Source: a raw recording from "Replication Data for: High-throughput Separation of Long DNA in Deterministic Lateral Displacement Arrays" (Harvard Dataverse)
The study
The authors drive purified, stained DNA by pressure through PDMS micropillar arrays (deterministic lateral displacement) and test how DNA length, concentration and flow speed affect its sideways position. There are no cells or enzymes; transport is passive.

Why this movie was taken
It is one of many recordings made at different pressures, at inlet and outlet and in two colour channels, to compare where DNA enters and leaves the array. The sample mixes phage T4 DNA (166 kbp, 8 µg/mL) and phage lambda DNA (48.5 kbp, 24 µg/mL) in about 1x TE with Pluronic, 22 °C. Grey is YOYO-3-stained lambda DNA (Cy5 filter, widefield); T4 was filmed separately. Pillars are unstained (pitch about 18 µm, gaps 2.8 µm, row shift 1/50). View: array inlet, with sample fed along one side beside DNA-free buffer; flow bottom to top (inferred). Pressure 3000 mbar, the highest used; mean gap speed about 34 mm/s. 10x, 1.6 µm/pixel; 148 consecutive frames, 101.7 ms apart, 0 to 14.96 s, exposure 100 ms. DNA crosses many pillars per frame, so individual molecules are blurred and apparent motion may be aliased. Flow start time is unknown. Contrast is fixed, gamma 0.7, with slight smoothing.

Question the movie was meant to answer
Where across the array width does the lambda DNA stream lie at the inlet at this pressure, and do its position, width or brightness change with time?

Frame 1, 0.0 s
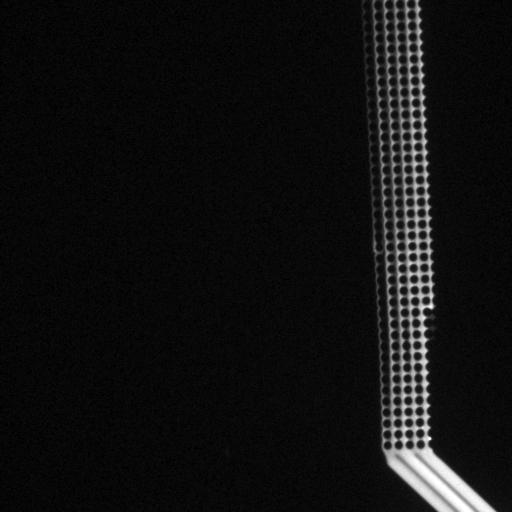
Pressure drives two phage DNAs through a lattice of PDMS pillars, and the signal here is only YOYO-3-stained lambda DNA; T4 is present in the mix but not seen. With nothing living or enzymatic involved, the molecules go where flow, pillar contacts and their own deformability take them. In deterministic lateral displacement, small particles generally zigzag along the mean flow, while those above a critical size bump along the inclined pillar columns. DNA has no fixed size: lambda coils about a micrometre across probably stretch strongly in 2.8 µm gaps at this speed. In other work 400 µg/mL lambda is about four times its overlap concentration [PMC10893274], so this mix, at 32 µg/mL in total, should lie below overlap at rest; once stretched, neighbouring molecules may still interact. The recording asks where the lambda stream starts, giving a reference for sideways movement at the outlet, and whether it holds steady.

Lambda is already flowing: it fills the angled feed channel and enters as a sharply bounded band about four pillar columns wide, roughly 75 µm, along one side. The neighbouring buffer is essentially dark, so little DNA has crossed into it. Downstream the band spans about five columns, its buffer-side lane dimmer and therefore poorer in DNA. Near the opposite edge, the DNA outline is interrupted for a few rows, perhaps by a boundary feature or partial blockage. The smooth signal is a 100 ms average over many molecules, so one frame cannot establish steadiness.

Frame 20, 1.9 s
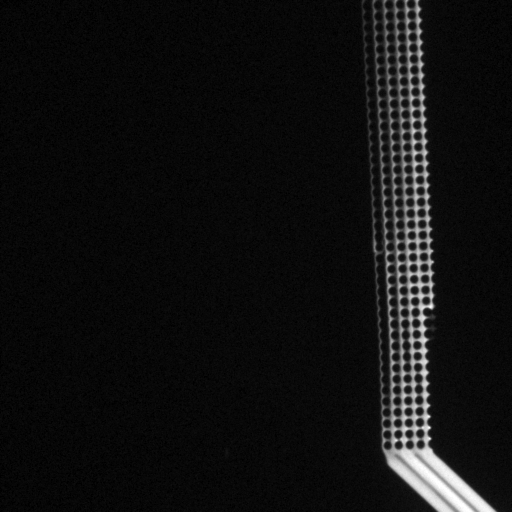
The lambda stream holds steady over these two seconds: its edges stay beside the same pillar columns. At about 34 mm/s in the gaps, DNA should cross the visible array in a few tens of milliseconds, so the molecules have been replaced many times. The unchanged pattern therefore shows a sustained flow and feed concentration, not resting DNA. Lambda coils typically diffuse well under a micrometre in that transit, which probably explains why the buffer stays dark and the boundary sharp.

At the outer entrance edge, DNA is not so steady. Spots between the first four pillar rows fill gradually to about 1.1 s, are lost within two exposures at 1.2 to 1.3 s, and are filling again by 1.9 s. Slow filling and sudden loss suggest that DNA collects in slow pockets beside the wall until drag, or a local flow instability, empties them.

The poorer buffer-side lane and the interruption along the outer edge persist. Since the band gains its fifth pillar column at that interruption, a step in the array boundary now seems likelier than a blockage. Only about 40 rows are visible, and a 1/50 shift moves bumped molecules less than one column over that distance, so this view says little about bumping versus zigzagging.

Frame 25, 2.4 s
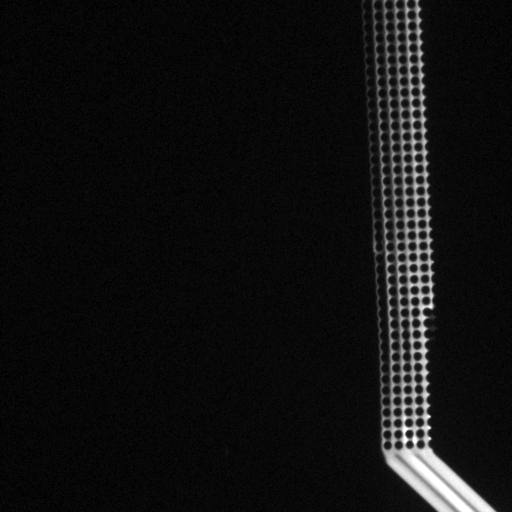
The lambda stream keeps its course and width, but at 2.4 s its feed delivers a DNA-rich parcel. The middle part of the feed channel is richer, and so are the gaps beside the third pillar column in the first rows, by about 35% on its buffer side and 15% on its outer side, both confined to roughly the first three rows.

A DNA-rich parcel, perhaps tangled or end-joined lambda molecules, could have reached the entrance late in the exposure. If it travelled with the flow it would otherwise cross the whole view in a few tens of milliseconds and leave a streak through all the rows. Retention against the first pillars would also confine the signal there. The lane directly downstream of the rich patch is about 6% poorer than usual over the next dozen rows, more than its normal variation. That fits a lump already partly obstructing the gaps, so arrival followed by snagging is plausible, though one exposure cannot settle it.

The stream's edges, the poorer buffer-side column and the DNA-free buffer do not shift, so the inlet position remains stable despite the fluctuation.

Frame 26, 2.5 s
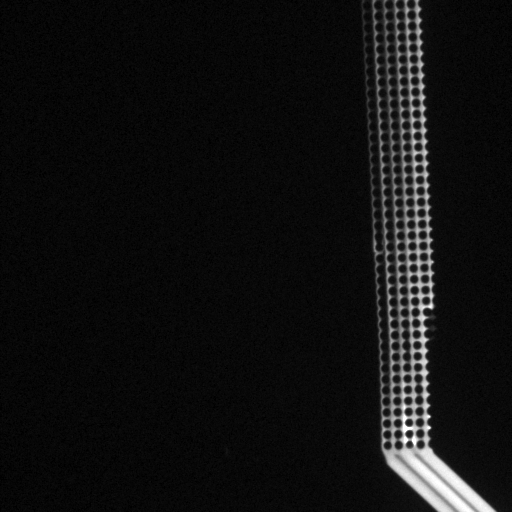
DNA is held up among the first few pillar rows instead of passing straight through. The rich patch beside the third pillar column outlasts another exposure and now reaches about the fourth row, brightest between the second and third, while the extra signal in the middle of the feed channel has faded. DNA moving with the flow would have left the view, so a parcel arrived and was retained.

The held DNA changes how the rest of the stream is distributed. The lane directly behind it loses about 15% of its signal over the downstream half of the view and its outer neighbour about 10%, while the thin strand along the stream's buffer side gains about 40% over its first 17 rows. A tangle or aggregate hooked on pillars would do this by partly blocking the gaps, starving the lanes behind it and diverting lambda toward the buffer side. A slow, elastic zone of crowded, stretched DNA could obstruct the flow similarly.

The outline itself does not move: the buffer-side strand carries more DNA at the same place, within about a micrometre. In the same exposure the wall spot between the first two rows is lost, probably stripped off by the disturbed flow.

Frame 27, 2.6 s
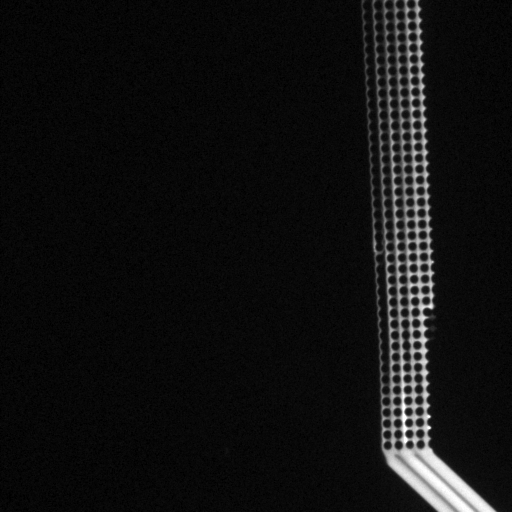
The retained DNA gives way and is swept down one lane. At 2.5 s the rich material lay on both sides of the third pillar column near the entrance. Now the branch beside the fourth column is gone, and a narrow streak runs between the second and third columns, brightest to about the sixth or seventh row but still about 30% above normal to nearly the thirtieth, roughly 500 µm downstream.

That sequence fits a tangle draped over pillars that has slipped to one side, released and been carried off during the exposure, leaving bright holding sites at the entrance and a fainter trail behind. The trail is far longer than the roughly 20 µm contour of stained lambda, so it is many molecules or one moving mass smeared by the exposure. From the fourth row to near the thirtieth within one exposure means at least about 4 mm/s, so this DNA is no longer creeping. A slow, exchanging DNA-rich zone explains the loss of one branch less directly.

The buffer-side strand is still 25 to 45% richer than usual and the lane between the third and fourth columns about 10% poorer downstream, so the diversion has not yet relaxed. The stream's outline stays put.

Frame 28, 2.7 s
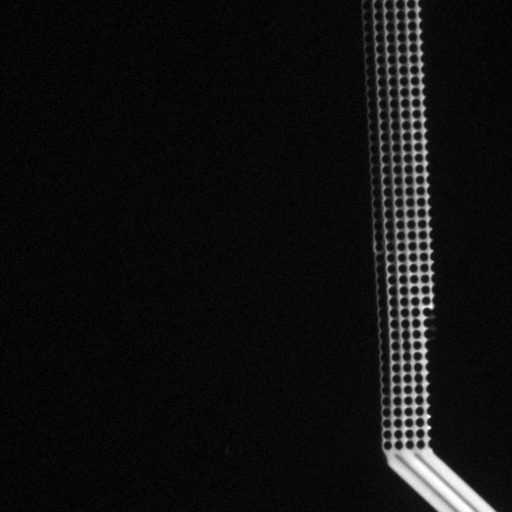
The retained DNA has cleared, and the entrance is back to its steady state. The lane between the second and third pillar columns matches its neighbours again, with no rich patch left at the first rows or farther downstream, so the episode lasted only about 0.3 s.

The buffer-side strand has also dropped back to its usual brightness in the same exposure. Since the extra DNA there came and went with the held material, local blockage and diversion explain it better than a change in the sample-to-buffer inflow. Drag probably pulled a temporarily hooked tangle free; dispersal into single molecules, or collapse of a short-lived DNA-rich zone, would look the same here.

Two small bright spots on the outer edge, near the third and fourth rows, did not clear with the streak; they are probably DNA collecting at the boundary, where the spot nearer the inlet, lost at 2.5 s, is slowly refilling. The stream's edges, width and poorer buffer-side lane are unchanged, so the disturbance left no visible mark on the inlet position.

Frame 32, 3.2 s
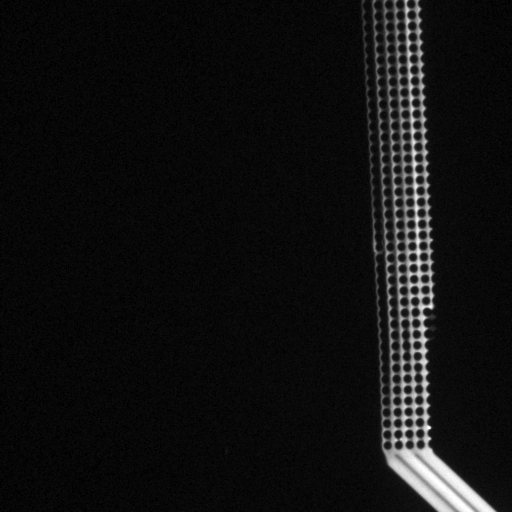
A second DNA-rich parcel arrives from the feed and runs down one of the band's outer lanes. At 3.1 s the outer part of the feed channel is richer, and the lane between the fourth and fifth pillar columns is about 13% richer from the entrance to about the seventeenth row. By 3.2 s that stretch is normal again and the same lane is about 28% richer from there to the edge of the view, some 400 µm. The enrichment passes from upstream to downstream between the two exposures, and it starts in the feed, so new supply explains it better than DNA pulled off the wall.

It was probably a compact tangle or aggregate that crossed without lasting hold-up, at no less than about 3 to 4 mm/s. The wall spot nearest the fourth row is lost in the 3.2 s exposure, just after the parcel has passed beside it, so the parcel may have stripped it; the spots nearer the inlet remain.

The outermost lane dims by about 7% beside the streak, perhaps because the parcel briefly disturbs the flow around it. Staying in one lane for this distance cannot separate bumping from zigzagging. The stream's edges and width hold.

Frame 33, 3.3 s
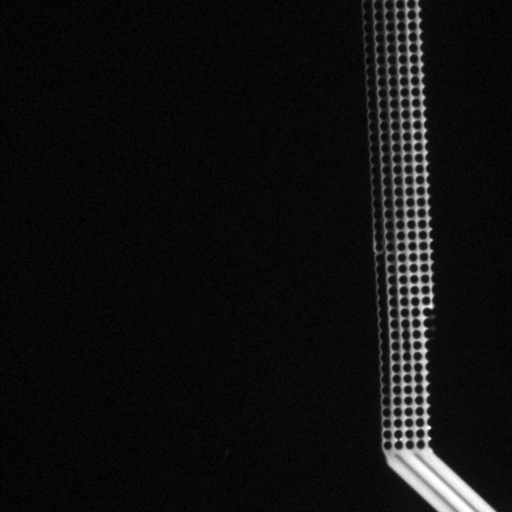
The second DNA-rich parcel has left the array, and lambda again fills the outer lanes evenly. At 3.3 s the lane between the fourth and fifth pillar columns matches the lane beside it along its whole visible length. The parcel was thus in view for only about two exposures, shorter than the hold-up at the entrance. Rapid clearing fits DNA carried through with the flow, which needs only a few tens of milliseconds to leave the view unhindered.

At the outer edge, the bright spot near the third row remains, so the passing parcel did not strip every site. A small bright spot between the first two pillars of the second column has been building since about 2.8 s, too slowly to be a parcel in transit, so DNA is probably collecting there as it does at the wall.

The stream's edges, width and poorer buffer-side lane are unchanged: two brief local enrichments have now passed without a lasting shift in inlet position.

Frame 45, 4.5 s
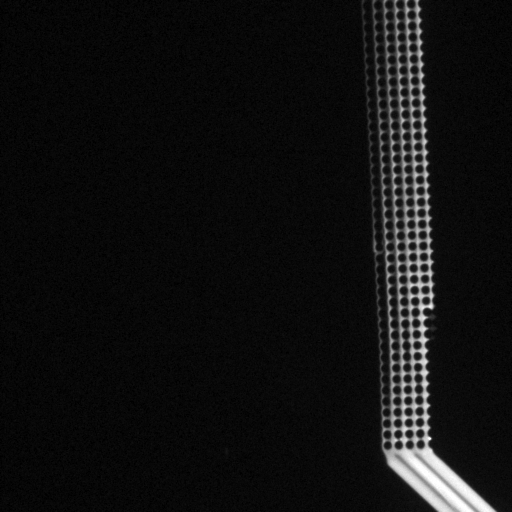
Lambda keeps flowing along the same course for another 1.2 s, so the two earlier disturbances left the feed and flow pattern intact. The stream keeps its edges, width and poorer buffer-side lane, with no comparable streak lasting in any lane and no detectable DNA spreading into the buffer.

What changes is the DNA held at the entrance. The spot in the second column is lost at 3.4 s and then refills and empties again. On the outer edge, the spot near the third row stays bright until 4.3 s and is lost over 4.4 to 4.5 s, together with the one near the fourth row, which had refilled since 3.2 s. The spot between the first and second rows does not take material from them: it has been filling since it was lost at 2.5 s and now stands out because the others have gone.

Each site therefore gains DNA slowly and loses it within one or two exposures. That fits weak capture on pillars or in pockets along the boundary, emptied by drag or unstable local flow, rather than progressive clogging, and it is too local to shift the stream.

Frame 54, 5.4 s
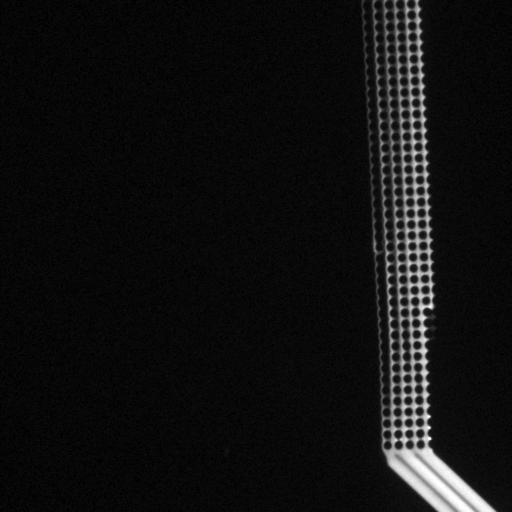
The lambda stream stays within the same outline, and its lanes carry a steady average supply, but their brightness flickers more the farther the DNA travels. In the inner lanes it varies by about 1% between exposures over the first few rows and by about 5 to 8% beyond the twenty-fifth; the buffer-side lane reaches about 10%. The lane between the first and second pillar columns fluctuates in this way without a sustained loss. The downstream changes in the outer lanes hardly follow those near the entrance, so the unsteadiness mostly arises inside the array rather than in the feed. Elastic flow fluctuations are known where concentrated lambda flows through pillar arrays [PMC10603618, PMC10893274]; at this lower concentration they are only a possible cause, alongside stray aggregates and local obstructions.

At the outer edge of the entrance, bright spots now sit beside each of the first few rows, not just the first gap. The two sites emptied at 4.5 s have refilled steadily over these 0.9 s, which supports repeated capture at preferred spots. No long streak is released.

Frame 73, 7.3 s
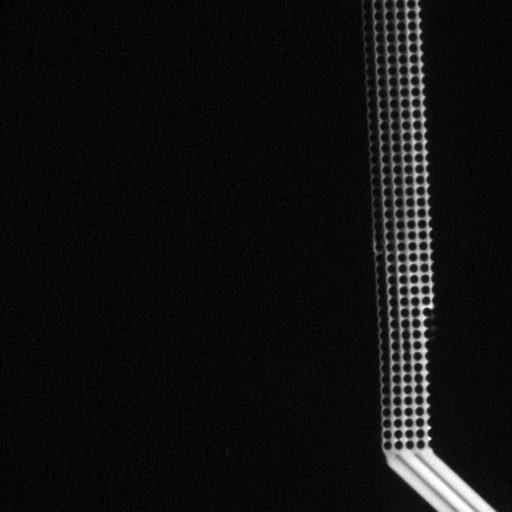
Lambda DNA keeps entering steadily, while the DNA held at the outer entrance edge turns over completely. The spot near the fourth row is lost at 5.8 s, and the two nearer the inlet at 6.1 to 6.2 s; these two then refill, so the bright spots at 7.3 s are new deposits. The fourth-row site also refills and is lost again at 7.3 s. No long streak follows any of these losses, so each deposit holds little DNA or leaves too fast to add much light to an exposure.

About 18 rows in, a short bridge of DNA runs sideways from the thin buffer-facing strand between neighbouring pillars and stays at the same site throughout. Material carried by the flow could not remain there, so DNA is caught on a pillar or a local obstruction steers passing molecules around it. Just downstream of it the strand brightens briefly around 5.8 to 6.1 s and then settles about a fifth dimmer than before, so some DNA held at this site was probably lost.

The poor buffer-side lane fluctuates but does not drift, and the stream's position and width are unchanged.

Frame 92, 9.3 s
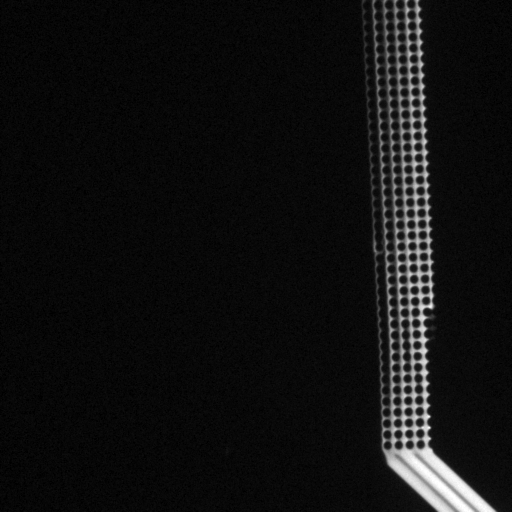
Lambda DNA holds its course for another two seconds, with the same outer boundary, poor buffer-side lane and thin buffer-facing strand. Brightness differences between exposures do not build into a trend. With transit taking only tens of milliseconds, this steadiness reflects continuously renewed DNA under stable inflow.

The DNA held at the outer entrance edge is again lost abruptly. The site near the third row empties at 7.7 s and refills; then all three sites lose their DNA within two exposures at 8.5 to 8.6 s. By 9.3 s they have refilled only to about a third to a half, which is why the spots look weaker than at 7.3 s. So sudden a loss, followed by steady recovery, rules out bleaching and gradual shedding as the main cause. Neighbouring sites emptying almost together suggests that a shared disturbance, such as a surge or unstable flow along the wall, strips them. No long streak is seen.

By contrast, the sideways bridge about 18 rows in stays put, so it is probably more firmly caught DNA or flow around a fixed obstruction. Neither site visibly shifts the stream.

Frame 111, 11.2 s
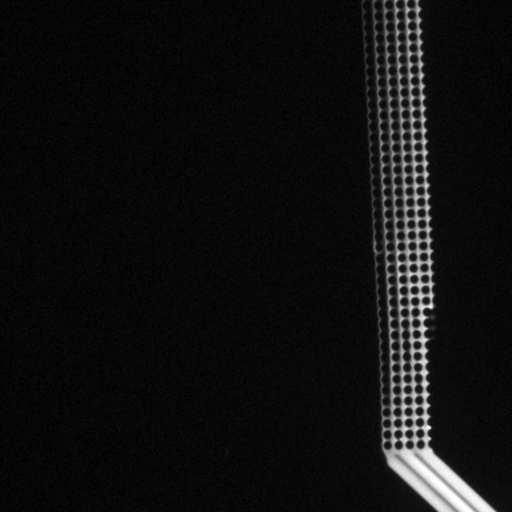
Lambda DNA keeps streaming through the same lanes for another 1.9 s, while each outer-edge site fills and empties on its own schedule. The site between the second and third rows has been filling without loss since 8.6 s and now stands out, while the site nearer the inlet emptied at 10.5 s and the one near the fourth row at 10.6 and again at 11.1 s. Because neighbours can differ in this way, their losses are not always driven by one shared surge. A richer parcel passing along the boundary could not brighten steadily for over two seconds, so capture and release at preferred sites is better supported. No long streak follows the losses.

At 9.7 s the middle of the feed is briefly richer and the lane between the second and third columns gains about 8% near the entrance: a weak parcel that leaves no hold-up.

The sideways bridge about 18 rows in stays at one site. Recordings of this device at 100 and 200 mbar show a bridge there too, with much more DNA caught beside it, so a fixed defect that can snag DNA is now likelier than a passing tangle.

The stream's edges, the poor buffer-side lane and the dark buffer hold, so these events do not move the inlet position.

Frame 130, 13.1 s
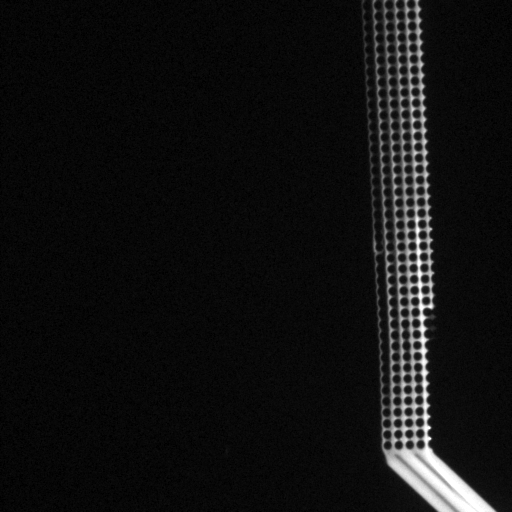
A third strong DNA-rich episode breaks the steady flow, again in the band's outer lanes. By 13.1 s a streak about 30% above normal runs in from the outer part of the feed channel, past the boundary step and between the fourth and fifth pillar columns, fading out about 21 rows in. DNA moving with the flow would cover that distance in a few tens of milliseconds at most, so the front either arrived late in the exposure or is being held back, perhaps as a tangle stretching over pillars.

The feed channel is strongly richer toward its outer side at the same moment, as it was at 3.1 s, so this DNA comes from upstream. Wall shedding does not explain it: the sites beside the first and second gaps are still full. A weaker parcel had crossed at 12.5 s, raising the lane between the second and third columns by roughly 10% over many rows for one exposure.

Before this the wall sites kept cycling, the second emptying at 11.8 s and the third at 12.7 s. The sideways bridge, poor buffer-side lane and stream edges hold, so the enrichment alters local brightness without visibly moving the stream.

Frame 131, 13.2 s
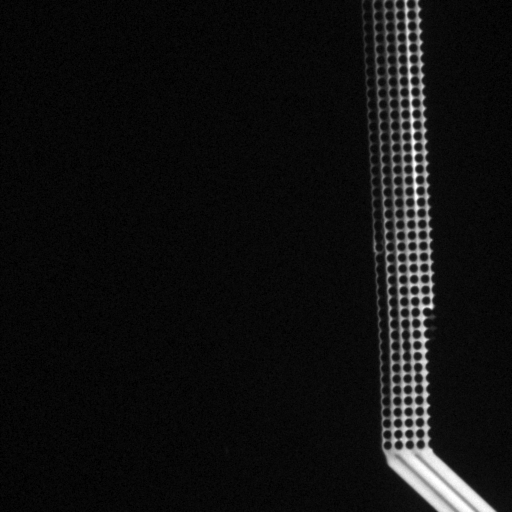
The third DNA-rich parcel is now sweeping out of the array, and the supply feeding it has ended. At 13.1 s its streak faded about 21 rows in; at 13.2 s it begins near those rows, in the same lane between the fourth and fifth pillar columns, and continues out of view. The extra DNA on the outer side of the feed is gone.

This handover suggests one compact parcel, probably entangled or aggregated lambda, whose path was split between two exposures, as at 3.1 to 3.2 s; continuous travel is likelier than a tangle held back over pillars. Covering about 20 rows per exposure sets a speed of at least roughly 3 to 4 mm/s, but the mean gap speed remains possible. A stretched tangle slipping one length downstream could look similar.

The wall sites beside the first three gaps are also left nearly empty in this exposure, the first two having been almost full at 13.1 s. The parcel, or the flow disturbance that came with it, probably stripped them as it passed.

The stream's edges, poor buffer-side lane and sideways bridge do not move, so the passing parcel leaves the inlet position unchanged.

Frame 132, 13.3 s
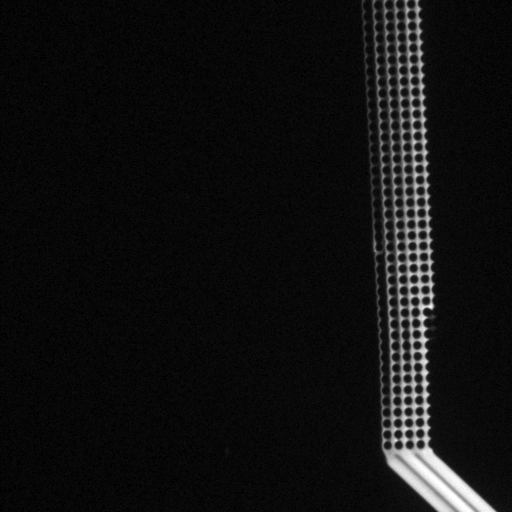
The third DNA-rich parcel has left the array, and lambda again fills the outer lanes evenly. At 13.3 s the lane between the fourth and fifth pillar columns matches its neighbours along its whole visible length, with nothing left snagged on the way. Complete clearing within one exposure supports a compact parcel carried straight through over a stretched tangle, which would more likely have left a trailing remnant. The camera is blind for under 2 ms between exposures, about three rows of travel at the mean gap speed, so the nearly continuous handover near row 21 also allows fast transport. A parcel that fast must be very DNA-rich to stand out; a slower one could carry less.

Unlike the first episode, this one shows no lasting hold-up at the entrance. The stream's edges, poor buffer-side lane and sideways bridge are unchanged, so the inlet position again survives a brief enrichment.

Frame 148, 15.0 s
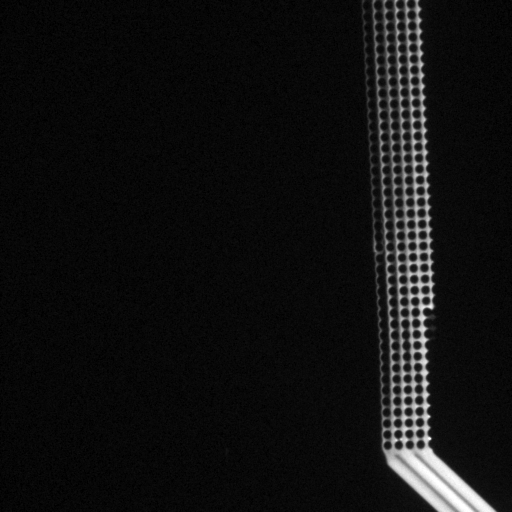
Lambda DNA runs in its steady state for the last 1.7 s: after the third parcel no new streak appears. The stream keeps its outer boundary, its poor buffer-side lane and the fixed sideways bridge about 18 rows in. Lane brightness still fluctuates more downstream than near the entrance, with no trend.

The outer entrance edge, stripped by 13.2 s, has been refilling throughout this interval. The site between the first and second rows has not emptied since and is bright at 15.0 s; the site near the fourth row emptied at 14.4 s and the one near the third at 14.8 s. Slow filling and sudden loss continue to the end, which fits reversible capture rather than growing blockage.

Over 15 s, then, lambda enters about four pillar columns wide along one side. Brief DNA-rich parcels and the filling and emptying of wall sites change local brightness, and one hold-up briefly pushed extra DNA into the buffer-side strand, but none visibly moves the stream's outline. This gives a stable inlet reference, but whether lambda bumps or zigzags must be judged from the outlet.

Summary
Pressure pushes stained lambda DNA from a side feed into the pillar array beside DNA-free buffer. Each exposure averages many molecules, which should cross the view in a few tens of milliseconds, so a steady pattern means steady supply and flow. From 0 to 15.0 s, lambda enters as a sharp band and follows the same lanes, with a poorer lane and a thin strand of DNA on its buffer side. Three strong DNA-rich parcels arrive from the feed. The first reaches the entrance at 2.4 s and is apparently held there; at 2.5 s the lanes behind it are 10 to 15% poorer and the buffer-side strand about 40% richer. It is swept out along one lane at 2.6 s and gone by 2.7 s. The second and third enter at 3.1 and 13.1 s, pass down the same outer lane in the next exposure and have left by 3.3 and 13.3 s. These are probably entangled or aggregated lambda. Meanwhile, DNA at three outer entrance sites repeatedly builds up over about a second or more and is then lost within one or two exposures. No progressive clogging is seen.

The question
The movie answers this clearly for the visible inlet. Lambda lies along one side, about four pillar columns wide at the entrance (roughly 75 µm) and about five after the boundary step (roughly 92 µm); most of the array width carries no detectable DNA. The buffer-side edge stays put to well within a micrometre in almost every exposure, and overall brightness varies by about 0.5% with no trend. Individual lanes flicker by about 1% near the entrance and by 5 to 10% beyond about 25 rows, also without a trend. Larger local changes come at 2.4–2.6, 3.1–3.2 and 13.1–13.2 s, with weaker ones at 9.7 and 12.5 s. Flow start-up, individual paths and sideways displacement toward the outlet are not resolved.

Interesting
1. DNA-rich parcels arrive intermittently, and the feed brightens as each of the three strong ones enters. They could be end-joined lambda, entangled clumps or mixed aggregates with unseen T4. Supply from the feed is well supported; composition is not. Heating and quick-cooling the sample to separate cohesive ends, diluting it, and filming both dyes together at millisecond exposure would distinguish these.

2. Three outer entrance sites fill slowly and empty abruptly, 6 to 11 times each in 15 s, sometimes together (1.3, 8.6, 13.2 s) and sometimes alone. The same sites show no such cycle in recordings at 100 and 200 mbar, so fast flow seems to be needed. DNA may collect in slow pockets beside the wall until drag or a local elastic instability strips it; vortices that form and shed are known from lambda at higher concentration in pillar arrays [PMC10603618]. High-magnification filming at several pressures and Pluronic concentrations, with bead controls, would test it.

3. A thin DNA strand borders the poor buffer-side lane and keeps to one pillar column, with a fixed sideways bridge about 18 rows in. The strand may be a small bumped fraction or a streamline set by the inflow. The bridge is probably a defect that can snag DNA, since it is also present at 100 and 200 mbar; the strand just past it dims by about a fifth around 6 s. Dye or small-bead tracers, brightfield imaging and a DNA-free flush would help separate these.

